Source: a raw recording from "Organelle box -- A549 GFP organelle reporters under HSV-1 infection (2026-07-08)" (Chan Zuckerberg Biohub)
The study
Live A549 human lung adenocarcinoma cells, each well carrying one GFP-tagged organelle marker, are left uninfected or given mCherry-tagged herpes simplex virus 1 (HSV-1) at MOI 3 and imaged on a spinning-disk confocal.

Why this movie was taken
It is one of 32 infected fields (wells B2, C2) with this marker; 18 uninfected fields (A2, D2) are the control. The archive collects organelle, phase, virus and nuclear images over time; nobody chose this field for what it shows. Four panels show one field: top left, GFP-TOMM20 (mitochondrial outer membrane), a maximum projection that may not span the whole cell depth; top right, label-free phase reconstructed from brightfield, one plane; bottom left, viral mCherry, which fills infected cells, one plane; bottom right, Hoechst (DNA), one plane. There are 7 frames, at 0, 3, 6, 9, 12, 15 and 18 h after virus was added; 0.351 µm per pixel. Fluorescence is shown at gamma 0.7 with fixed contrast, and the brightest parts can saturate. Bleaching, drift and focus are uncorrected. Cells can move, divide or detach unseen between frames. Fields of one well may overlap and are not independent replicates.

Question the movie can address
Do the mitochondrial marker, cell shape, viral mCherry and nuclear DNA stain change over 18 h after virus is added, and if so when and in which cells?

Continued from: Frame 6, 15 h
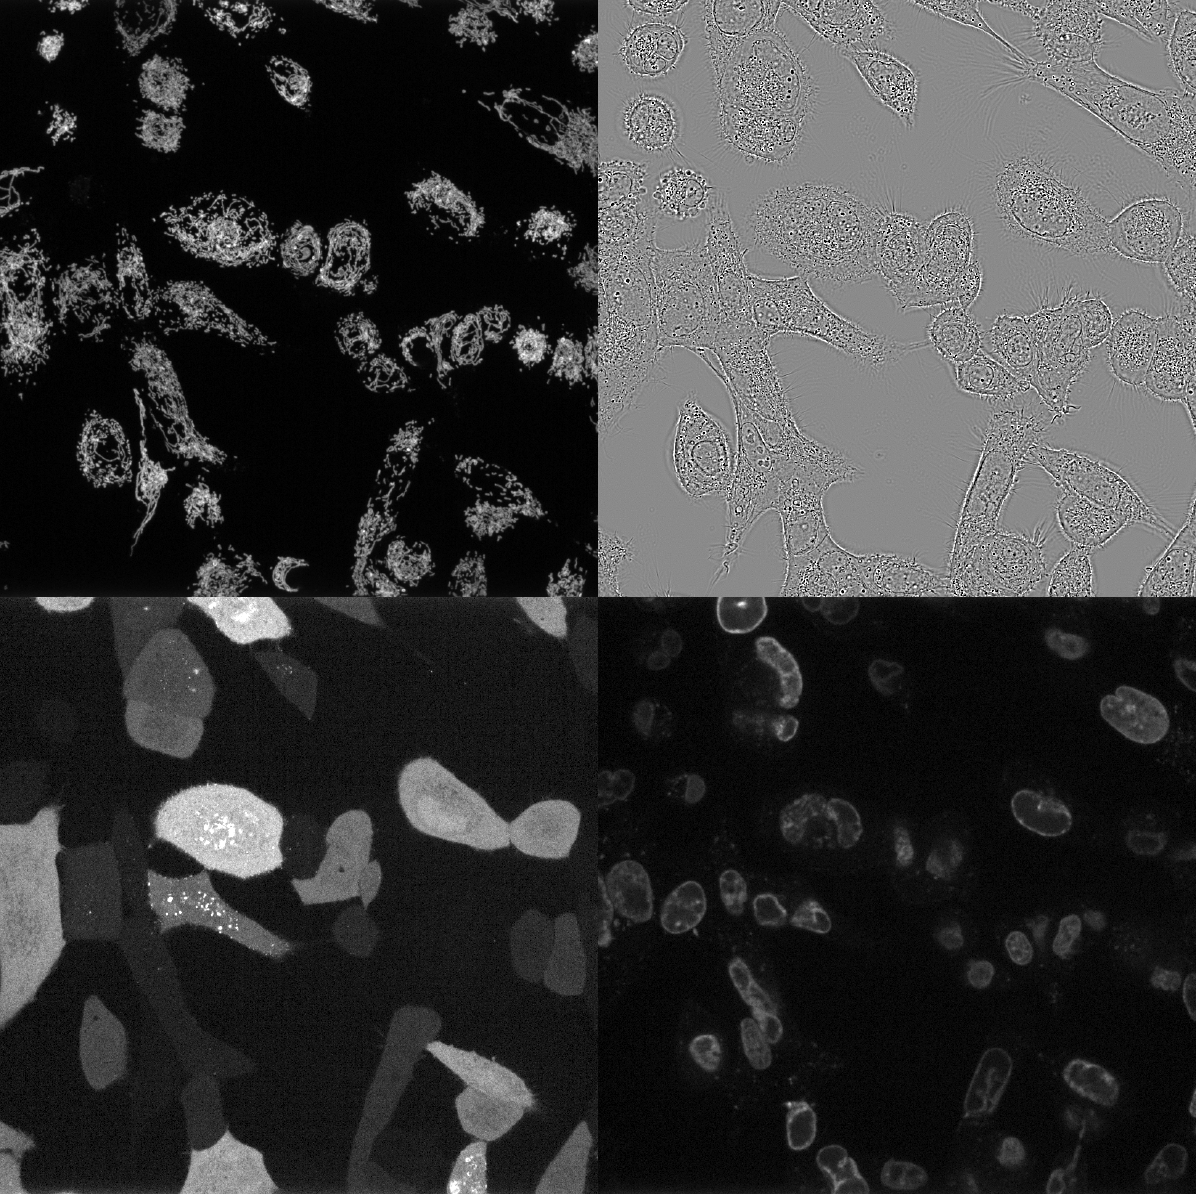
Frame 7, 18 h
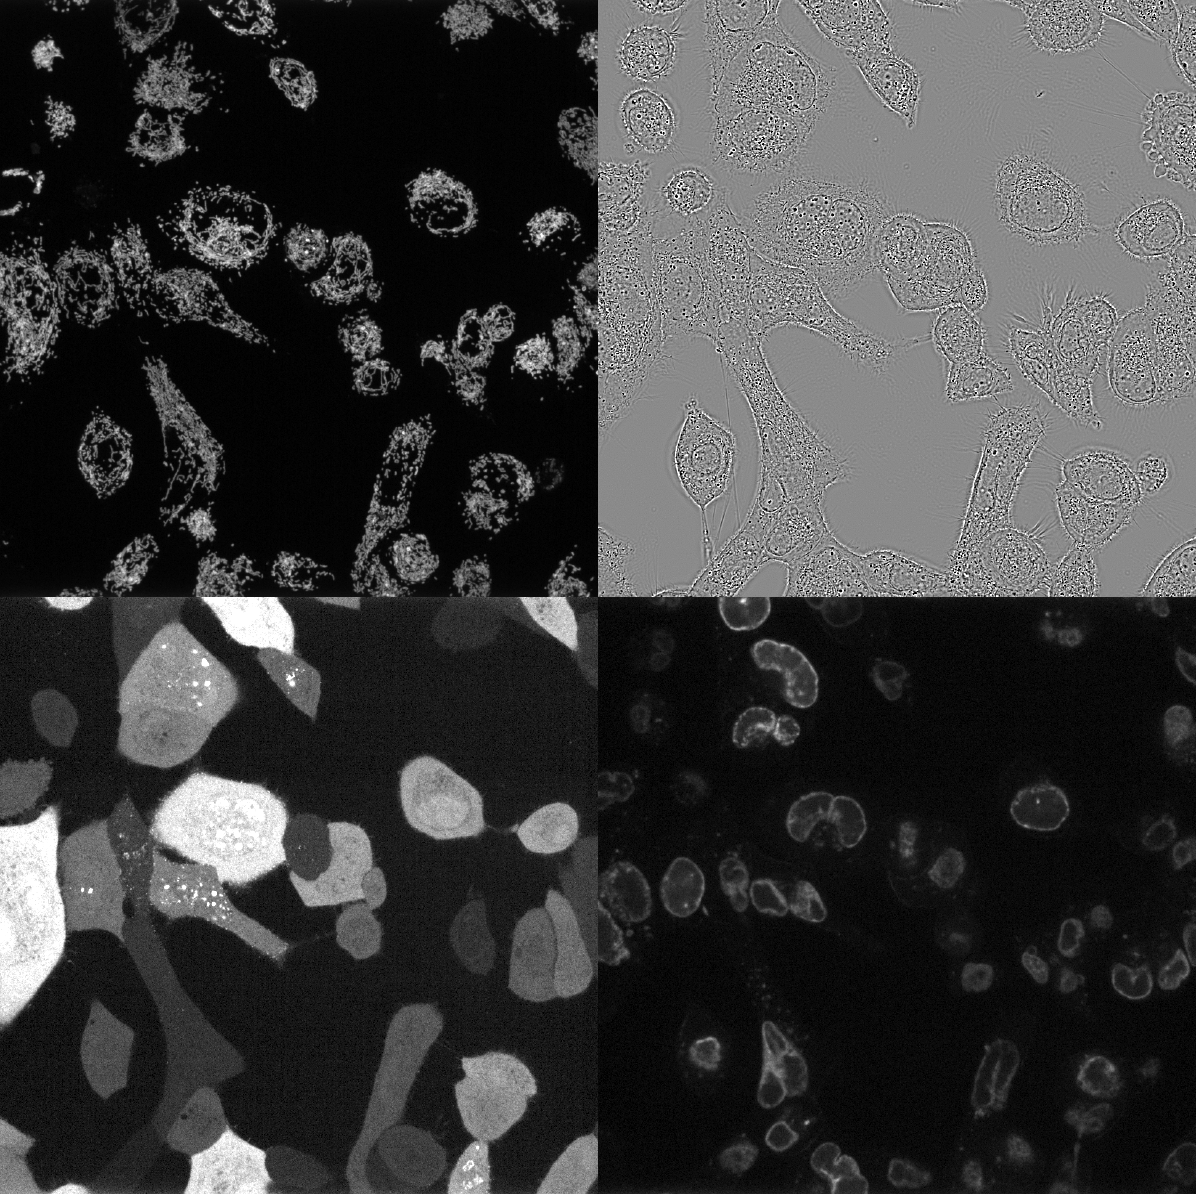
By 18 h HSV-1 expression has reached at least four in five cells: strong positives have brightened further, some to saturation, and the upper-left rounded cells that lagged at 15 h are weakly positive or still near background. Puncta have appeared or enlarged in several cells, including the upper pair, so they probably develop as viral protein accumulates.

More nuclei show thin DNA-rich rims around dim interiors, notably the paired nuclei of the central cell and the curved upper nucleus, supporting chromatin displacement by replication compartments. TOMM20-labelled mitochondria now ring the nuclei of the central and upper-right cells, mostly as short pieces, perhaps through fission and loss of microtubule tracks; HSV-1 ICP0 dismantles microtubules in other cells (PMC2882321). A weakly positive lower-left cell still has threads, so remodelling may lag expression.

The stretched upper-right cell has retracted, leaving a thin tether to its neighbour. At the right edge, a spread mCherry-negative cell with long mitochondria is replaced by a rounded, blebbing one, still without mCherry and probably the same cell; undetected infection, stress or early death could explain this. The narrow spindle cell has left its place; a weakly positive cell now lying just below may be it. No condensed, dividing chromatin is visible.

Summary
HSV-1 turns each A549 nucleus into a site of viral transcription and replication, while the mitochondria and cytoskeleton adapt around it. From 0 to 6 h no viral mCherry was detectable. The cells moved, some divided, and their TOMM20-labelled mitochondria formed longer, more connected threads. By 6 h several cells had contracted, and from 6 to 15 h the sheet shrank from about 88% to 71% of the field. At 9 h about one cell in five expressed mCherry, including cells already compact at 6 h. Expression then rose within cells and appeared in more of them, reaching most by 15 h and at least four in five by 18 h. From about 9 to 12 h, and widely by 15 to 18 h, textured nuclei gave way to DNA-rich rims around dim interiors, probably because viral replication compartments displaced host chromatin, as described elsewhere (PMC6832731). After 9 h mitochondria shortened and often gathered around nuclei, probably through altered fission, fusion and transport. Nuclear number rose little after the early divisions. Cell shape followed no single path: the central cell contracted and then spread, others stayed elongated, and the upper-right cell stretched and then retracted.

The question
Largely answered for the field, less so for single cells. Viral mCherry is absent through 6 h, present in a minority at 9 h and in at least four in five cells by 18 h. Three uninfected fields never show it. They also closed their gaps, gained roughly 40 to 80% more detected nuclei, showed few or no chromatin rims and kept mitochondrial connectivity roughly steady after 3 h. This field and two infected fields of well C2 instead retracted from about 9 h, gained little in nuclear number, developed rims and lengthened, then shortened, their mitochondria. These changes therefore go with virus treatment. Rims are strongest in mCherry-positive nuclei; the one rimmed nucleus without mCherry at 12 h belonged to a cell positive by 15 h. Hoechst also dims in uninfected fields, so much of its fall, to about a third here, is probably bleaching or dye dilution. Shape changes are weakly linked to reporter level in individual cells. Few wells were compared, and three-hour gaps make some cell identities uncertain.

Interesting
1. Puncta do not simply follow total mCherry. At 15 h the elongated cell below the central one has many large puncta over modest diffuse signal, while the very bright left-edge cell has few. They may be viral assemblies or aggregates whose formation depends on infection stage. The mismatch is clear; their identity is unknown. Capsid staining, electron microscopy and photobleaching recovery could test this.

2. Detectable expression starts more than 6 h apart between cells: some are positive by 9 h, others first between 15 and 18 h. Onsets more than 3 h apart are known at MOI 5 in Vero cells (PMC5671993). If MOI 3 held and infection were random, about 95% of cells should receive an infectious dose, so many late cells may be slow primary infections. Confidence is low, since effective dose is unknown and spread is possible. Blocking secondary entry with neutralising antibody and tracking cells at shorter intervals would separate these.

3. Two changes came before detectable mCherry: contraction of several cells, and longer mitochondria across the field at 3 to 6 h. Mouse fibroblasts show infection-induced elongation (PMC11045090), while human monocytic cells show fragmentation at 18 h (PMC8609356); this field resembles both in turn. The sequence is moderately certain. Early viral effects are favoured by the uninfected fields, but exposure to the inoculum could contribute. UV-inactivated virus, mock inoculum and adhesion reporters would help.

